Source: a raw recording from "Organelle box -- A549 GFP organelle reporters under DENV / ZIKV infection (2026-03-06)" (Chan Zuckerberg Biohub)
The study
Live human lung adenocarcinoma A549 cells, each well carrying one GFP-tagged organelle marker, were imaged in 3D every 6 h on a spinning-disk confocal, with Dengue virus, with Zika virus, or uninfected (two replicate wells).

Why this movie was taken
It is one field of many in a collection made to record organelles and cell shape over time under infection; nobody chose it for what it shows. This is Zika well D2 (9 fields with this marker); comparison fields come from Dengue well C2 and uninfected wells A2 and B2. Left panel: GFP-TOMM70, marking the mitochondrial outer membrane, as a maximum projection that may not span the full cell depth (gamma 0.7, fixed contrast, brightest parts can saturate). Right panel: the same field in label-free phase, one plane. Scale 0.353 µm per pixel. Four frames, at 0, 6, 12 and 18 h after the first; filming began a few hours after virus was added, exact delay and dose not given. No channel reports which cells are infected. Cells can move, divide or detach unseen between frames. Bleaching, drift and focus are uncorrected.

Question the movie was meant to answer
Do the mitochondrial network, cell shape or cell number change over 18 h in this Zika-exposed well, and if so, how and in which cells?

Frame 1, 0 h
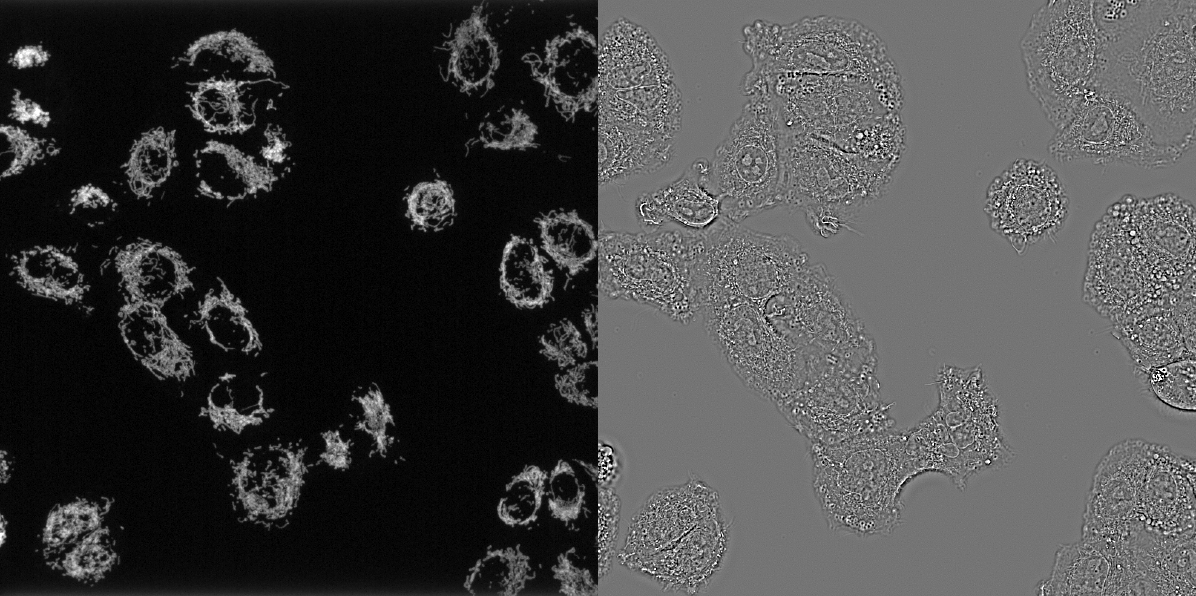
These A549 cells grow as flat epithelial islands, and each keeps most of its mitochondria in a basket around the nucleus, which appears as a dark oval ringed by GFP-TOMM70. TOMM70 is an outer-membrane receptor that hands chaperone-bound precursor proteins to the import channel; in other work it also helps relay antiviral MAVS signalling. Fusion, fission and transport along microtubules normally set the network's shape. Zika replicates on ER membranes, which contact mitochondria, and flaviviruses have been reported to either elongate or fragment the network depending on virus and cell type, so the experiment asks which way, if any, these cells go.

At this first time point most networks are tubular and look healthy: threads wrap the nuclei, some cross above or below them, and one cell in the upper island extends a long tubule far from its nucleus. Shorter pieces and small rings lie among them, as expected of a network in balance. Cells already differ, though. A few small ones, including a narrow cell at an island edge, hold dense, bright clumps, probably because they are thicker or less spread, and one isolated cell is rounded. Virus was added hours earlier, so this is not a pre-infection baseline, and nothing identifies infected cells.

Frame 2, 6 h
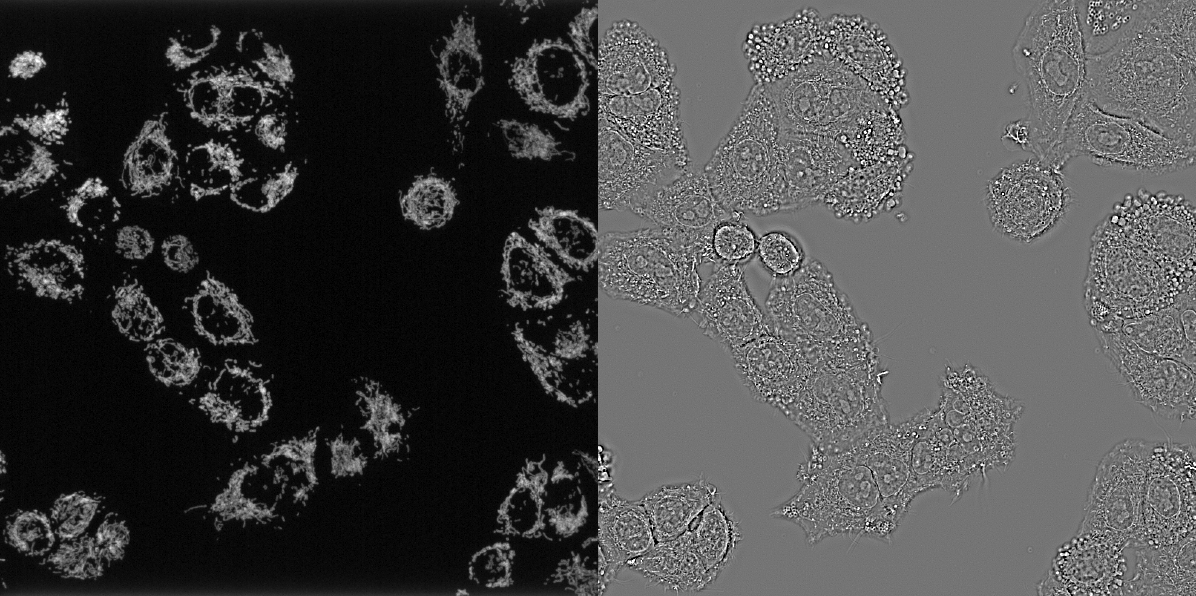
The cells are still cycling, so virus exposure has not stopped division across this field. In the central island, two neighbouring cells with tubular baskets have given way to four smaller ones: a tight pair of rounded cells, most likely daughters just out of mitosis, and a second pair already flattening. The large lower central cell has become two abutting nuclei with a cleft between them, and the lower-left cluster and the top of the upper island also hold more cells. One upper cell now clearly shows two touching nuclei inside a single basket; at 0 h its mitochondria already formed a column beside a second gap, so it is more likely a long-standing binucleate cell than a fresh daughter pair.

Mitochondria have shortened in some cells only. The cell left of the rounded pair now carries more short pieces, while nearby cells keep long threads. Fission accompanies mitosis, but this cell shows no sign of dividing; early infection or ordinary stress are possible.

Refractile vesicles or blebs stand out along several islands' margins, especially on the upper island's new outer cells. Some were there at 0 h in a different focus, and uninfected wells have equally vesiculated cells, so they are not evidence of Zika vacuolation. The isolated round cell persists with a thread-like basket, which argues against mitotic rounding at either time.

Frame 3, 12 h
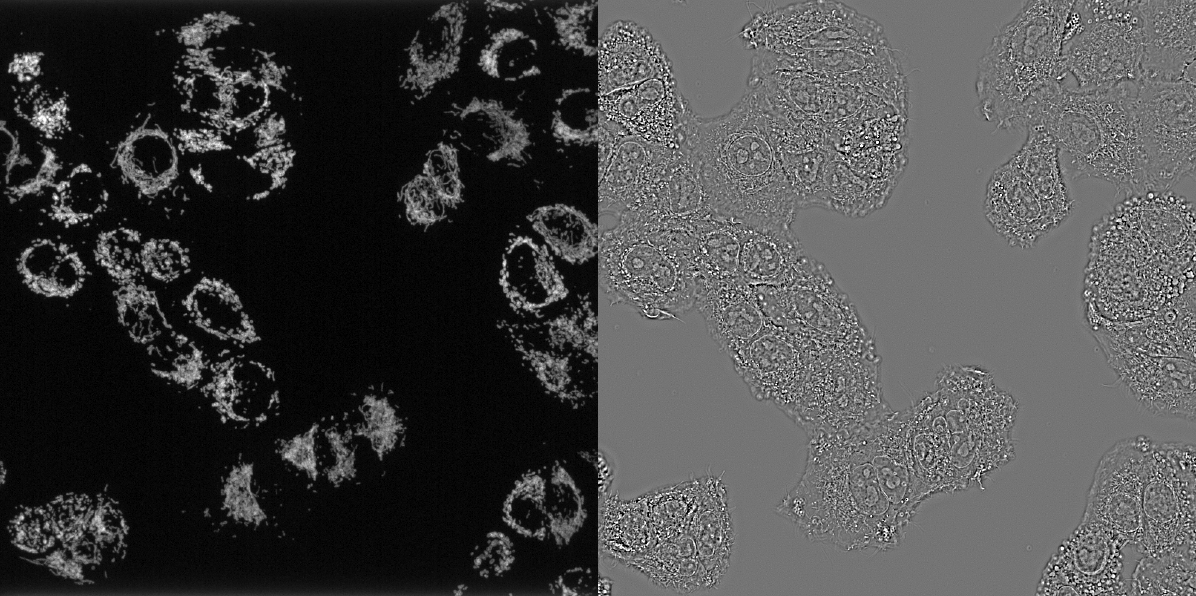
Mitochondria have fragmented in much of the central island. The spindle-shaped cell there exchanged its threads for beads, and the former rounded pair has spread and rejoined the island with mostly dots and small rings. Their upper-left neighbour is beaded too. This shortening suggests fission outpacing fusion, perhaps through DRP1 activity or loss of OPA1-driven fusion; the rounder pieces may also be swollen. Mitosis cannot easily explain it: the spindle-shaped cell did not visibly divide, and in an uninfected well a cell caught in cytokinesis had daughters with threads 6 h later.

The change is patchy. A cell in the upper island keeps long bundled tubules, as do several upper-right cells, and one of the central island's second daughter pair still has threads across its nucleus. That patchwork could reflect uneven infection, since Zika fragments mitochondria in neural stem cells and a glioblastoma line [PMC7785723], but uneven sensitivity to stress would look similar.

The upper island's outer cells have flattened and lost most of their marginal vesicles, as daughters do when they respread, while the cell at its right margin stays packed; progressive viral vacuolation is not supported. The isolated round cell has spread and now holds two nuclei and two thread-rich mitochondrial baskets, so it has probably divided since 6 h.

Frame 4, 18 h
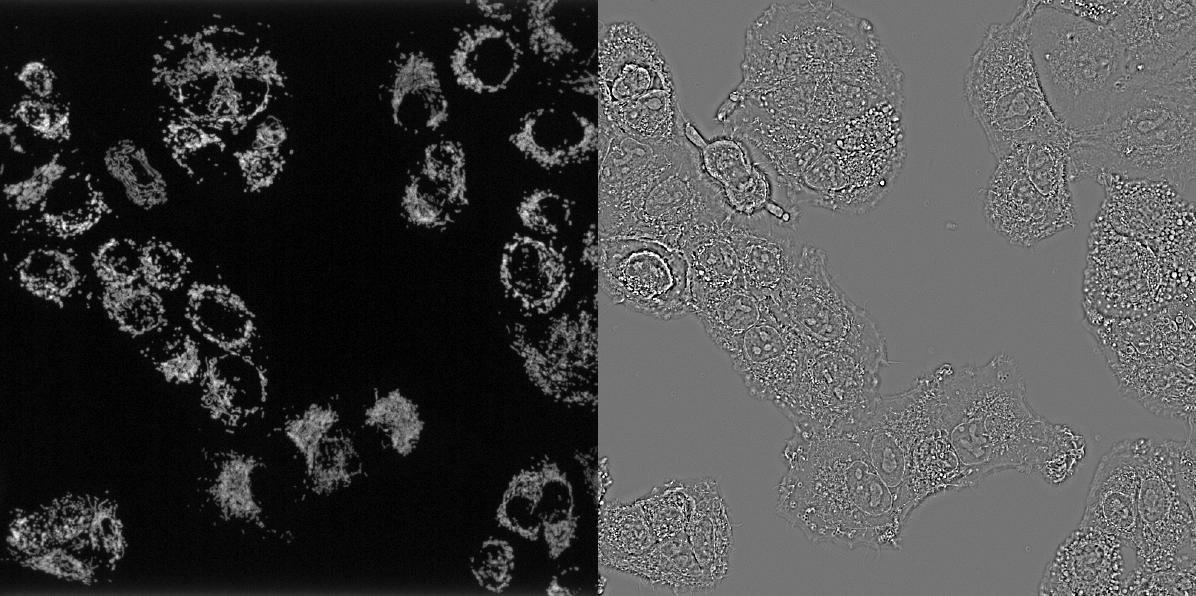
Mitosis continues alongside fragmentation. At the upper island's edge, where the cell with long bundled tubules sat, a refractile dumbbell is now held by stout processes at both ends, most likely that cell in late division. Its mitochondria are still threads and lie in both lobes, so the network is being shared between daughters.

Fragmentation has also reached new cells. The pair descended from the isolated round cell had long threads at 12 h and now carries mostly short rods and dots, and several spread upper-right cells now hold short rods and grains. The pair's networks were tubular after its probable division, so mitotic fission is a poor explanation. The central island stays beaded, but the lower central cells keep dense, fine networks, so the response remains uneven. Across the field, the density of free mitochondrial ends is about a quarter above its 0 h value, a rise also seen in a second field of this well but not in three uninfected fields. A Zika effect is therefore plausible, although infected cells are unmarked and other differences between wells remain possible.

The cell left of the central island has drawn its body up around its nucleus, and a cell in the upper-left island shows a similar lobed, refractile outline. The first keeps its mitochondria in a perinuclear ring about as wide as before, with nucleolus-like bodies inside, so mitosis is unlikely; it may be retracting or dying. Similar refractile cells occur in uninfected wells, and no widespread loss is visible.

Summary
A549 cells keep their mitochondria around the nucleus as a network shaped by fission, fusion and microtubule transport. At 0 h, already hours after virus was added, TOMM70 showed mostly tubular networks. By 6 h, divisions had added cells to several islands, including a rounded, probably just-divided pair beside the central island, and one neighbouring cell carried more short mitochondria. Refractile vesicles stood out at several island margins, some of them present from the start.

By 12 h, much of the central island held beads and small rings, while other cells kept long tubules. Vesicles had thinned on the upper island's respreading cells but still packed one neighbour, and the isolated round cell had become a probable daughter pair. By 18 h, that pair's threads and those of several upper-right cells had shortened, and the central island remained beaded. One upper cell, tubular at 12 h, was probably in cytokinesis, with thread-like mitochondria in both halves. Fission outpacing fusion, or swelling, would explain the beads.

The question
The movie and its comparison fields answer it partly. Mitochondria changed from mainly tubular at 0 h to beaded in much of the central island at 12 and 18 h, with wider shortening by 18 h; the lower central cells kept fine, dense networks. The density of free mitochondrial ends rose by about a quarter over 18 h here and in a second field of this Zika well, against roughly −9 to +6% in three uninfected fields and +5 to +11% in one Dengue field. Imaging alone should have affected the uninfected wells too, so a Zika effect is plausible. It is not proven: infected cells are unmarked, the two Zika fields share one well, and wells can differ in density and health. Cell shape changed mostly through spreading and probable mitosis; two cells became refractile by 18 h for unknown reasons, as some do without virus. Cell number rose from roughly 34 to just over 40 mitochondrial baskets, mainly between 0 and 6 h, without widespread loss; overlap and movement across the field edges prevent an exact count. Vesiculated margins also occur in uninfected wells and do not mark infection.

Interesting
1. Beaded mitochondria cluster among neighbours at 12–18 h. Local viral spread, shared ancestry or a shared microenvironment could explain this. I am moderately sure of the clustering, much less of the cause. Track lineages, stain viral NS3 or envelope protein at the end, and test spatial correlation against uninfected wells.

2. A neighbouring pair in the lower central group, probably sisters from a division between 0 and 6 h, holds its mitochondria mainly on the nuclei's outer sides, away from the shared border, at 12–18 h, with a hint of this at 6 h. This could reflect centrosome position or delayed redistribution after division. Confidence is moderate for the arrangement, low for the cause. Image microtubules and centrosomes every few minutes, with and without virus.

3. In the upper island, a column of mitochondria separates two large nuclear gaps inside one basket at every time point, though the second gap is less complete at 0 h. Two nuclei touch there at 6 h and no border is seen between them. A binucleate cell from failed cytokinesis or fusion is therefore likelier than a new daughter pair; a two-gap basket in an uninfected well shows that virus is not required. Confidence is moderate. Membrane and DNA labels with full-depth, frequent imaging would settle it.

